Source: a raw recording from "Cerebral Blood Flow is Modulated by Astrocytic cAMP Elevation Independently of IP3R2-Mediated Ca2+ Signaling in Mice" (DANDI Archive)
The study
Astrocytes wrap the brain's blood vessels. The authors ask whether raising astrocyte cAMP, using the blue-light-activated cyclase bPAC, changes vessel diameter, and whether this needs calcium release through IP3R2. Control mice, IP3R2 knockouts, startle and whisker stimulation serve as comparisons.

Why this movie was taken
It is one of several whisker-stimulation recordings in control-group mice, here a 12-week-old male C57BL/6j under ketamine-xylazine; the session label reads ROI2, whisker 2 min. Somatosensory cortex is seen from above with a one-photon macroscope. Albumin-mScarlet labels plasma, so vessels are bright. Left: fluorescence. Right: smoothed change from the first 20 s, -5% (black) to +5% (white), mid-grey none. Bright lines along both walls mean widening, dark lines narrowing; one bright and one dark wall means movement. The clip runs 0 to 318 s, 160 frames, each averaging 10 raw frames (2 s). Stimulation lasted 2 min but its start is not stored. Small sideways shifts were corrected and broad brightness changes divided out; slow, even vessel brightening can come from background bleaching. Scale not recorded; orientation may be rotated or mirrored. The recording may be uneventful.

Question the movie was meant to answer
Do the surface vessels change in diameter during the recording with whisker stimulation, and if so which ones, when and in which direction?

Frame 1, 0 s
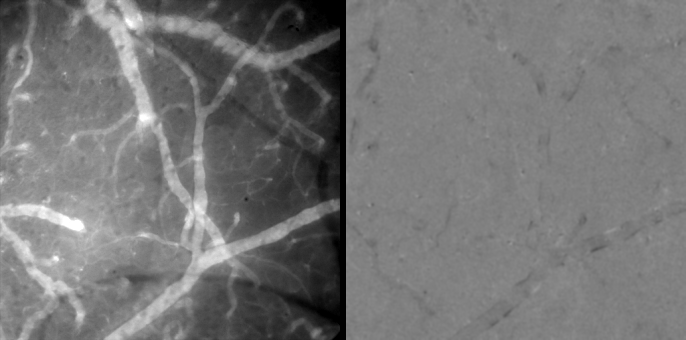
The pial network on the surface of the somatosensory cortex is carrying blood at what looks like its resting calibre under ketamine-xylazine. Albumin-mScarlet stays in the plasma, so it outlines the lumen and not the wall: broad trunks cross the surface, finer branches leave them, and some vessels end abruptly, probably where they dive into the cortex. Two long vessels cross near the centre without obviously merging, and one appears to join the large oblique trunk, which suggests a draining vein. The other may be an arteriole, but shape alone cannot settle this.

In other work, whisker deflection excites barrel-cortex neurons, whose signals, with contributions from endothelium and perhaps astrocytes, relax arteriolar smooth muscle and raise local flow. Veins have little contractile muscle and change calibre less and more slowly. Here, no cyclase is being driven; this control recording tests how far sensory input alone moves these vessels.

The difference map is nearly uniform, as expected inside its own baseline. Faint dark streaks along the oblique trunk and a few branches show slightly less plasma signal than the 20 s average, but no vessel has clear matching lines on both walls. They may reflect small fluctuations in flow, calibre or position, so I would not call any vessel constricted yet.

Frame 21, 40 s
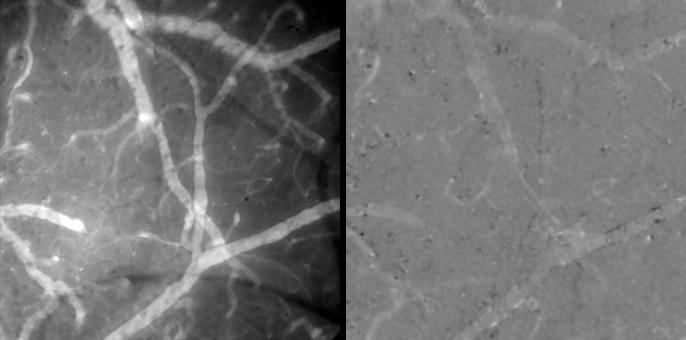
No surface vessel takes on a new diameter in these 40 s, so either stimulation has not begun or any response is still below detection. The faint streaks at 0 s deepened at 2 s into dark lines along both walls of the straight central vessel, its two feeders and the oblique trunk, and were gone by 4 s. So brief a change, in vessels that look like one draining tree, favours a passing change in the plasma next to the wall over a change in muscle tone.

The lumens of small vessels also fluctuate. A thin, looping vessel beside the central crossing brightens along its length around 26-32 s, then fades by 40 s, while the winding vessel at the field's edge dims and re-brightens within about 8 s. Because albumin labels plasma and red cells exclude it, these vessels are probably passing plasma-rich and cell-rich stretches in turn, though a small focus shift could contribute.

The oblique trunk and other broad vessels brighten slightly across the whole lumen, which background bleaching could explain. The straight central vessel shows a faint dark line on one side near 28 s, too brief to call narrowing.

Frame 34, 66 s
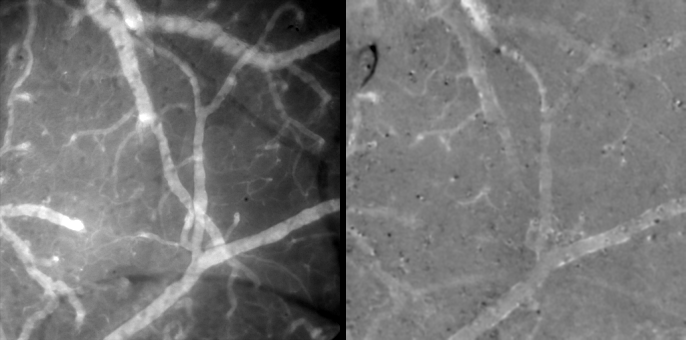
Blood filling changes abruptly near 62 s, after some 20 s of only minor fluctuation, but no vessel yet holds a new diameter. At 62 s the straight central vessel and its feeding branches darken along both walls, as does much of the oblique trunk they seem to join. The lines are gone by 64 s, and by 66 s the same vessels are brighter than before across the lumen.

Two dark walls would normally mean narrowing, but reversal within about 2 s in what look like veins makes active constriction unlikely. More probably, red cells briefly spread into the plasma layer beside the walls as cell-rich blood drained downstream, followed by plasma-richer blood; a brief fall in venous pressure is another possibility. The neighbouring crossing vessel shows no such lines, which argues against a field-wide focus shift, and matched walls argue against sideways movement.

The node of a small forked branch flashes with plasma at 62 s, and at 66 s the winding edge vessel has darkened sharply in one stretch while small branches nearby fill, so flow is probably being redistributed. The same paired darkening occurred at 2 s, so it need not mark stimulation onset; a lasting response would.

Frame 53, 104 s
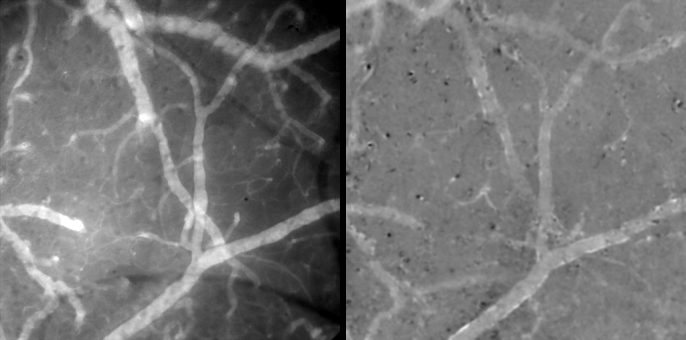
The disturbance near 62-66 s leaves the draining vessels richer in plasma but does not start a whisker-driven dilation. The oblique trunk steps brighter between 64 and 68 s, too fast for bleaching, with both walls bright until about 70 s, and much of that gain remains. Its downstream-looking half measures about 2% wider through 66-90 s; a thicker plasma layer would mimic so small a widening. The possible arteriole brightens only gradually. Its middle stretch measures about 3% wider, mostly at one wall, while its ends do not follow, so dilation remains unproven.

By 72 s the side branches that had filled with plasma are close to baseline. The dark stretch of the winding edge vessel recovers more slowly, turns brighter than baseline by 92-98 s and fades again by 104 s, probably as the ratio of plasma to red cells changes.

The two feeders of the straight central vessel also exchange roles: the curved one carried the brighter blood at 66 s and turned dark at 72-76 s, and the other is the brighter at 104 s, consistent with variable streams meeting in a vein. One small forked branch keeps its extra plasma signal throughout.

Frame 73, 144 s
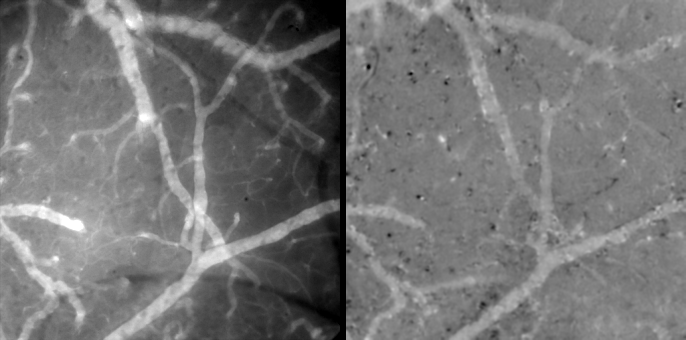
The microvessels keep changing their filling, while the larger surface vessels hold their calibre, so this interval still shows no whisker-driven dilation. The small forked branch loses its extra plasma signal by 124 s, regains it by 130 s and is near baseline at 144 s, as expected if red-cell-rich and plasma-rich blood alternate. The winding edge vessel also swings both ways.

Two slower changes stand apart. The thin looping vessel beside the central crossing has lost plasma signal by about 116 s and, despite brief partial recoveries near 120 and 134 s, stays below its starting level to 144 s. More red cells or slower flow could explain that, as could a slight focus shift. A short microvessel stretch on a side branch of the possible arteriole steps brighter at 110-114 s and then stays steady, without the flicker it had before. It may be filled with plasma behind a stalled red or white cell; most cortical capillary stalls last under 8 s in other work (PMC10495839), so this would be a long one.

The presumed veins dim briefly along both walls, in the feeders at 112 s and the oblique trunk from 142 s. The possible arteriole does not share this.

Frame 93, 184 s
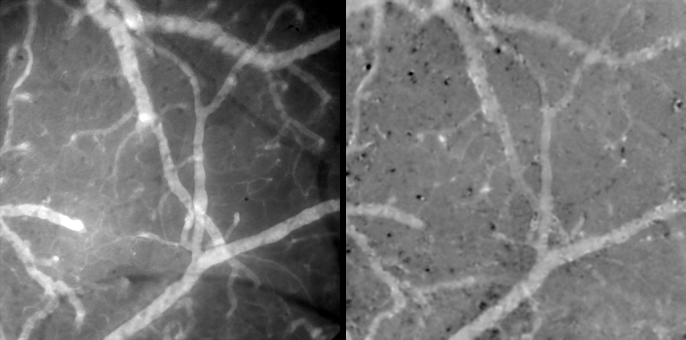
The presumed veins repeat the disturbance seen near 62 s: at 150 s the straight central vessel, both its feeders and the oblique trunk darken along both walls, and by 154 s the same walls are brighter than their surrounding average. They brighten again at 168 s. The possible arteriole and the upper trunk show no such lines, so a shared change in the plasma layer of one draining tree, or in venous pressure, is likelier than muscle contraction. Its return also makes a single stimulus onset a poor explanation.

At 150 s the small forked branch beside the possible arteriole flashes with plasma, as it did at 62 s, and is back near baseline by 154 s. The winding edge vessel is dark at 150 and 164 s and recovers by 184 s, when one feeder and the forked branch are also mildly brighter. A common cause for these smaller changes is not shown.

The curved feeder darkens repeatedly, probably as red-cell-rich blood passes. The thin looping vessel stays below its starting level and recovers only partly by 184 s, while the short bright stretch on the side branch remains steadily full of plasma. No trunk has clearly widened.

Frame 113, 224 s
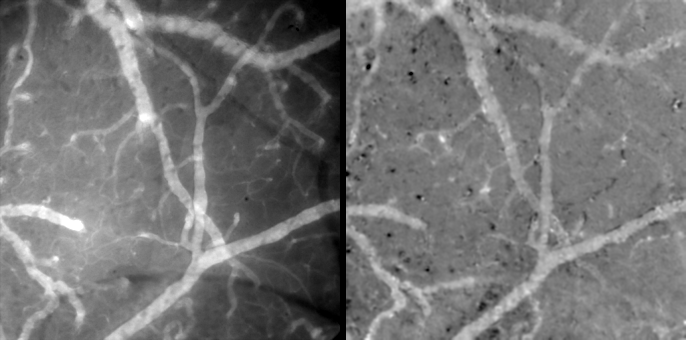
Plasma and red cells keep redistributing, and the small vessels do not move as one group, so the mild shared filling at 184 s does not look like a stimulus response. The side branch that carries the steadily bright stretch keeps filling to a peak at 208 s, and its fine twigs gain plasma from about 190 s, while the feeders of the straight central vessel are dim. The forked branch peaks later, at 218-222 s.

The presumed veins darken and brighten together again. At 202 s the curved feeder darkens across its lumen and part of the oblique trunk along both walls; at 212-218 s the feeders and the trunk's other half brighten along both walls. Each phase lasts seconds, so lasting narrowing or widening is not shown. At 206-210 s the straight central vessel darkens along the side where the curved feeder enters, so a red-cell-rich stream probably stays beside one wall after the venous junction.

The thin looping vessel nearly regains its starting level by 194-196 s, loses plasma signal again, most strongly at 210 s, and partly recovers by 218 s. The possible arteriole stays evenly brighter without paired wall lines, so dilation remains undetected.

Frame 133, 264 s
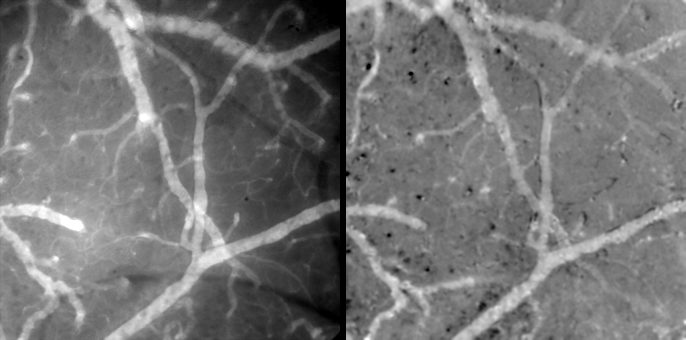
A side branch of the possible arteriole abruptly changes its filling, while no surface trunk holds a new diameter. The short stretch that has been steadily full of plasma for nearly two minutes loses its extra signal between 230 and 234 s, and the fine twigs beside it drop below their starting level in the same seconds. The stretch sinks below its own starting level by about 250 s. The parent branch and its tip peak at 226-230 s, dip, and brighten again by 264 s. The step suits a stalled microvessel reopening to red cells, though a lasting shift of flow to another twig, or a small local displacement, could look similar.

The winding edge vessel fills by 230 s, empties at 234 s, refills by 238 s, fades by 244 s and is bright again from 250 s. The curved feeder's dark line returns at 264 s, with a matching dark line on the same side of the straight central vessel, as a red-cell-rich stream would give.

If the whole 2 min stimulus lies within this clip, it began by about 198 s. The possible arteriole's even brightening, without paired wall lines, therefore argues against a large, sustained dilation here.

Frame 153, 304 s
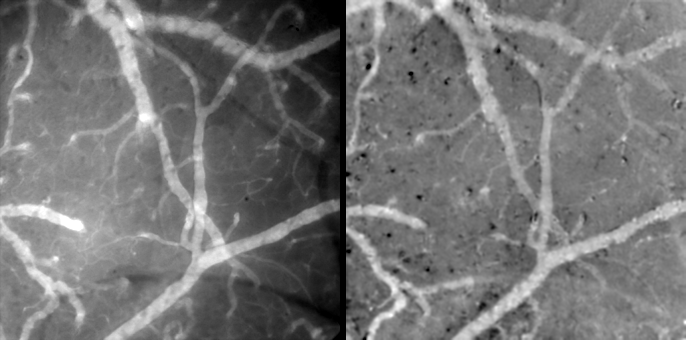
The microvessels keep exchanging plasma-rich and cell-rich blood, while the trunks hold their calibre, so late in the recording there is still no detectable whisker-driven dilation. From 278 s the small forked branch beside the possible arteriole fills with plasma, brightest at the node where the fine twig from the possible arteriole meets its arms. It stays bright to about 292 s, has weakened by 296-298 s and rebounds at 302 s. Node and arms rise and fall together, as they did in its earlier flashes, so the node belongs to the vessel, perhaps where it turns down into the cortex.

At 292 s the oblique trunk and both feeders darken along both walls again, more weakly than at 62 and 150 s, and the lines soon fade. The possible arteriole again takes no part. The curved feeder fills with plasma at 284 s and carries its one-sided dark line again at 290 s and 304 s, which suits a shifting red-cell-rich stream better than a wall tightening on one side.

The thin looping vessel is dark at 290-292 s and recovers by 304 s. The possible arteriole and oblique trunk remain evenly brighter, without lasting paired wall lines.

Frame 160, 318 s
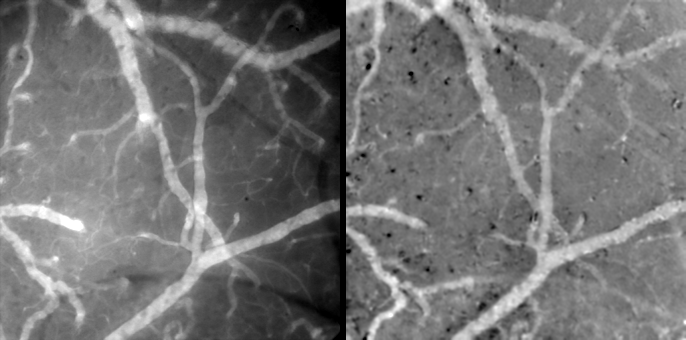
The recording ends with the trunks near their starting calibre and the fine vessels still exchanging plasma-rich and cell-rich blood. The curved side branch of the possible arteriole fills by 306-308 s and fades by 314 s. The forked branch and its node, brightest at 302 s, also return to baseline by about 314 s. The thin looping vessel darkens briefly at 310-312 s, and the curved feeder's one-sided dark line weakens by 318 s, as expected if a red-cell-rich stream shifts or thins.

Across the whole clip, no surface vessel shows a sustained dilation or constriction. At the end the trunks measure within about 3% of their starting width. Only the middle stretch of the possible arteriole was wider for long, by 2-3% and mostly at one wall, while its two ends stayed the same or shrank slightly. In other work, a single whisker under ketamine-medetomidine widens pial arterioles by about 6% on average (PMC8270975). Anaesthesia, weak drive or a field outside the responsive barrels could explain the lack of response here. A small, local dilation remains possible, because a deeper lumen also holds more labelled plasma and the trunks' brightening cannot be assigned wholly to bleaching.

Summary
Pial arterioles normally supply active cortex by relaxing their smooth muscle, while venules drain it and change calibre less. Here the trunks held their calibre, and the changes lay mainly in how vessels were filled. Albumin-mScarlet marks plasma, which red cells exclude, so brief brightening and dimming probably reports plasma-rich and cell-rich blood passing.

One connected tree, the straight central vessel, its two feeders and the oblique trunk, repeatedly darkened along both walls together, most strongly at 62 and 150 s and more weakly at 2, 202 and 292 s, each time for only seconds. Brighter walls often followed, as at 66-70 and 154 s. The possible arteriole and the upper trunk never did this, which supports reading the tree as veins. The oblique trunk also stepped brighter at 64-68 s. Meanwhile small vessels changed on their own schedules: one short stretch of a side branch of the possible arteriole filled with plasma at 110-114 s, stayed steadily bright and emptied abruptly at 230-234 s, while a thin looping vessel stayed below its starting plasma signal from about 110 s to beyond 180 s. Trunks brightened gradually to the end, presumed veins and the possible arteriole alike.

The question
No surface vessel showed a convincing sustained change in diameter. Trunk widths ended within about 3% of their start. The middle stretch of the possible arteriole measured 2-3% wider from about 40 s, mostly at one wall, but its two ends did not follow. Paired dark wall lines appeared several times, always in the presumed veins and always reversing within seconds, so they are more probably changes in the plasma layer or venous pressure than constriction. They were already present at 2 s and recurred to 292 s, so they do not mark one 2 min stimulus.

The movie answers the question partly. It argues against a lasting dilation along the possible arteriole of the 6% average reported for pial arterioles with a single whisker under ketamine-medetomidine (PMC8270975). The same width measure follows a slow narrowing of about 6% in another control animal. It cannot exclude a smaller or local change. Stimulus onset is unknown, arterioles are not identified for certain, and weak drive, anaesthesia or a non-responsive field remain possible.

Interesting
First, the paired wall darkening was shared across the presumed venous tree and absent from the possible arteriole and upper trunk. A change in the plasma layer beside venous walls, or a brief pressure change such as an irregular breath, could cause it. I am confident the events are shared, but not of their cause. Labelled red cells with breathing and blood-pressure records would test it.

Second, the side-branch stretch stayed full of plasma for nearly two minutes, almost without flicker, then emptied within about 4 s as its twigs lost signal too. A stalled microvessel that reopened would fit, though most capillary stalls are far shorter (PMC10495839). The step is clear; the cause is a guess. Line scans of red cells in that branch would show it.

Third, at 206-210 s and 264 s the straight central vessel darkened only on the side where the curved feeder enters, when or soon after that feeder carried darker blood. This suggests streams that stay unmixed after a venous junction. I am moderately confident; high-speed imaging of labelled red cells would test it.

